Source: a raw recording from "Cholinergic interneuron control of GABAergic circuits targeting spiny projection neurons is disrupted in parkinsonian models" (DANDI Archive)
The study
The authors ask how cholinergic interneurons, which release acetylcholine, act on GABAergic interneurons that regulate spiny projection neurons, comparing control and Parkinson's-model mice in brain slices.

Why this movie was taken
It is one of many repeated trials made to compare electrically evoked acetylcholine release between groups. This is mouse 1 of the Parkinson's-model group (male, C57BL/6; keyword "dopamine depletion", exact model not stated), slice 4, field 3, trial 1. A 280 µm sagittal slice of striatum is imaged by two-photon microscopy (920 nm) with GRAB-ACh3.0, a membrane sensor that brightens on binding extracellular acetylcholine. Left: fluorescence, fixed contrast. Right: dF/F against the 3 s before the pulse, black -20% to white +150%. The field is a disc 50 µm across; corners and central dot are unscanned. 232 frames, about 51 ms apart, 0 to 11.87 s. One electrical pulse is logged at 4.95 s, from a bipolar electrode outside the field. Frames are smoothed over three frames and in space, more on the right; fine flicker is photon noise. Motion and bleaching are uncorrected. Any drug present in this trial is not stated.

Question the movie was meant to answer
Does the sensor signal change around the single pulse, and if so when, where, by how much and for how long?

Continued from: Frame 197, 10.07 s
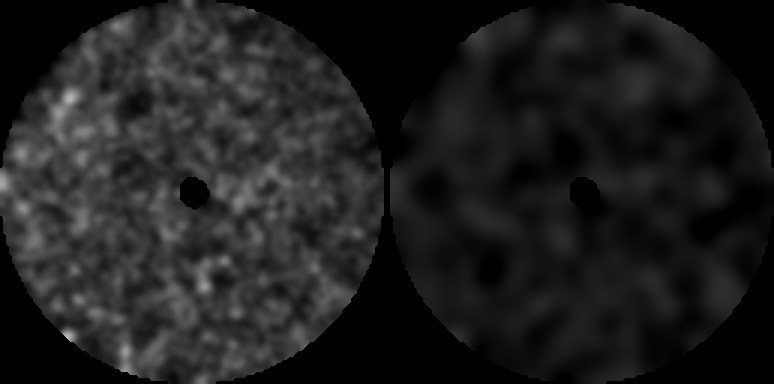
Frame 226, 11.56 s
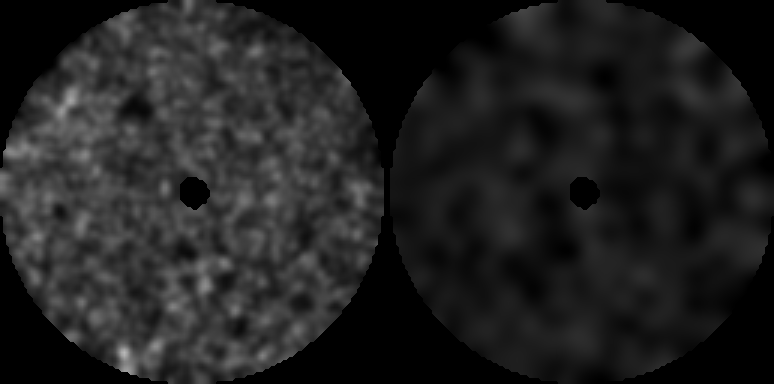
The striatal neuropil stays at rest to 6.6 s after the pulse, with no further field-wide release of acetylcholine. GRAB-ACh3.0 sits about 4-5% below its pre-pulse level. Weak patches, including a brief brightening at one rim at 10.59 s, do not persist or spread, as expected of noise. The deficit has built up gradually since before the pulse, so slow bleaching is a likelier cause than lower cholinergic tone. The main sensor-poor gap and the sensor-rich spot near it persist, so the same tissue is still in view.

The trial thus shows one brief response: acetylcholine signal rose across nearly the whole field at the pulse, peaked within about 100 ms at roughly 70-90% in much of it, and faded over about 200 ms to near baseline within a second. Cholinergic axons in this dopamine-depleted slice can still release acetylcholine synchronously, and the tissue can clear it. Whether either is altered requires the control trials.

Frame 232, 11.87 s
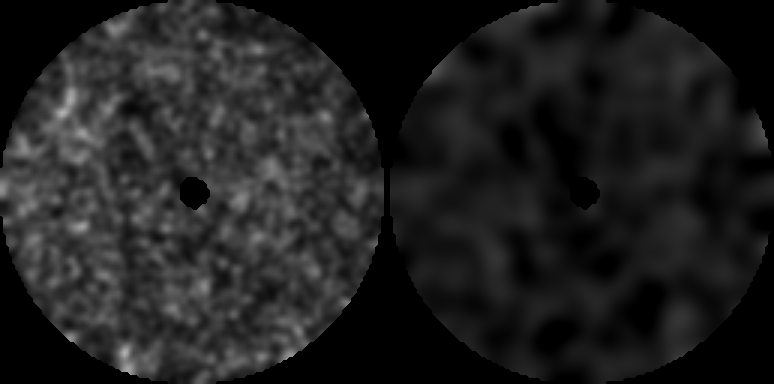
The striatal neuropil ends the recording at rest, about 6.9 s after the pulse, with no further synchronous release of acetylcholine. GRAB-ACh3.0 stays about 5% below its pre-pulse level, the end of a slow decline that probably reflects bleaching. The light and dark patches become stronger in the last frame on both sides of zero, as expected if the final average has fewer raw frames to draw on, so they probably reflect more noise and not local release or loss. A faint arc of signal near one rim at 11.61 s breaks up within about 100 ms, faster than the roughly 200 ms decay would allow for a clear release event.

The main sensor-poor gap and the sensor-rich spot near it remain recognisable, so the tissue has held its position. The quiet ending adds no sign of a delayed aftereffect, but sparse or tonic firing of cholinergic interneurons would remain hidden in this baseline.

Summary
Striatal cholinergic interneurons release acetylcholine from dense axons, acetylcholinesterase destroys it quickly, and GRAB-ACh3.0 brightens on membranes the transmitter reaches. From 0 to 4.83 s the neuropil stayed at rest, with no field-wide release, although steady or unsynchronised firing could be hidden in that baseline. At the pulse, many axons probably released together: sensor signal began rising in the 4.88 s average, reached roughly 70-90% above baseline over much of one half around the centre by 4.93 s, and covered most of the rim by 4.98-5.04 s, with patches of 110-140%. Three-frame averaging explains the early start, and scanning from the rim inward explains the late rim. The tissue also shifted by about 0.6 µm at the pulse and slid back over about two seconds. The signal was falling broadly by 5.09 s, with a decay of roughly 200 ms that probably outlasts free transmitter. By 6.01 s it was near baseline. No second wave followed to 11.87 s, only a slow decline of about 1% per second that began before the pulse and is probably bleaching.

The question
Yes. GRAB-ACh3.0 rose once, at the pulse to within the averaging, across nearly the whole field but unevenly. The field average was 9% at 4.88 s, 42% at 4.93 s, 77% at 4.98 s and 80% at 5.04 s, its peak; one flank averaged about 100%. It fell to 35% by 5.19 s, 11% by 5.45 s and under 2% by 6.01 s. The movie answers when, where, how much and how long clearly for this trial, less so for micrometre-scale pattern. It cannot show whether dopamine depletion altered release: in the few other trials compared, control peaks were about 13% and 45%, and depleted peaks ran from about 20% to 140%, so fields differ too much for single trials to decide. Undisclosed drugs also limit interpretation.

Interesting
1. One flank responded most, averaging about 100% against 80% on the opposite side, and kept a few percent of excess to about 6 s. Its resting sensor signal was also above average, so a dim baseline does not explain it. Most of the centre-to-rim difference is scan timing. Axon density, recruitment or responsive sensor may vary over tens of micrometres. Confidence is moderate for the unevenness and low for its cause. Averaging trials, moving the electrode and staining cholinergic axons afterwards would test it.

2. The decay nearly fitted a single course of roughly 200 ms with no plateau, suggesting one brief release; the larger response of a control trial faded at about the same pace. Confidence is moderate, but the sensor may set much of this pace. In other striatal slices, a drug that inhibits acetylcholinesterase prolonged the evoked signal of this sensor [PMC13449880], so clearance can shape it too; the same test here, with a faster sensor, would help.

3. The tissue jumped by about half a micrometre with the pulse and took about two seconds to return, far longer than the acetylcholine signal. Confidence is high for the movement and low for its cause, which could be mechanical or a brief swelling of stimulated tissue. It changes the field average by less than 1% but inflates spots at the edge of the sensor-poor gap, so single hot spots should not be read as release sites. Pulses with sodium channels blocked would separate the causes.

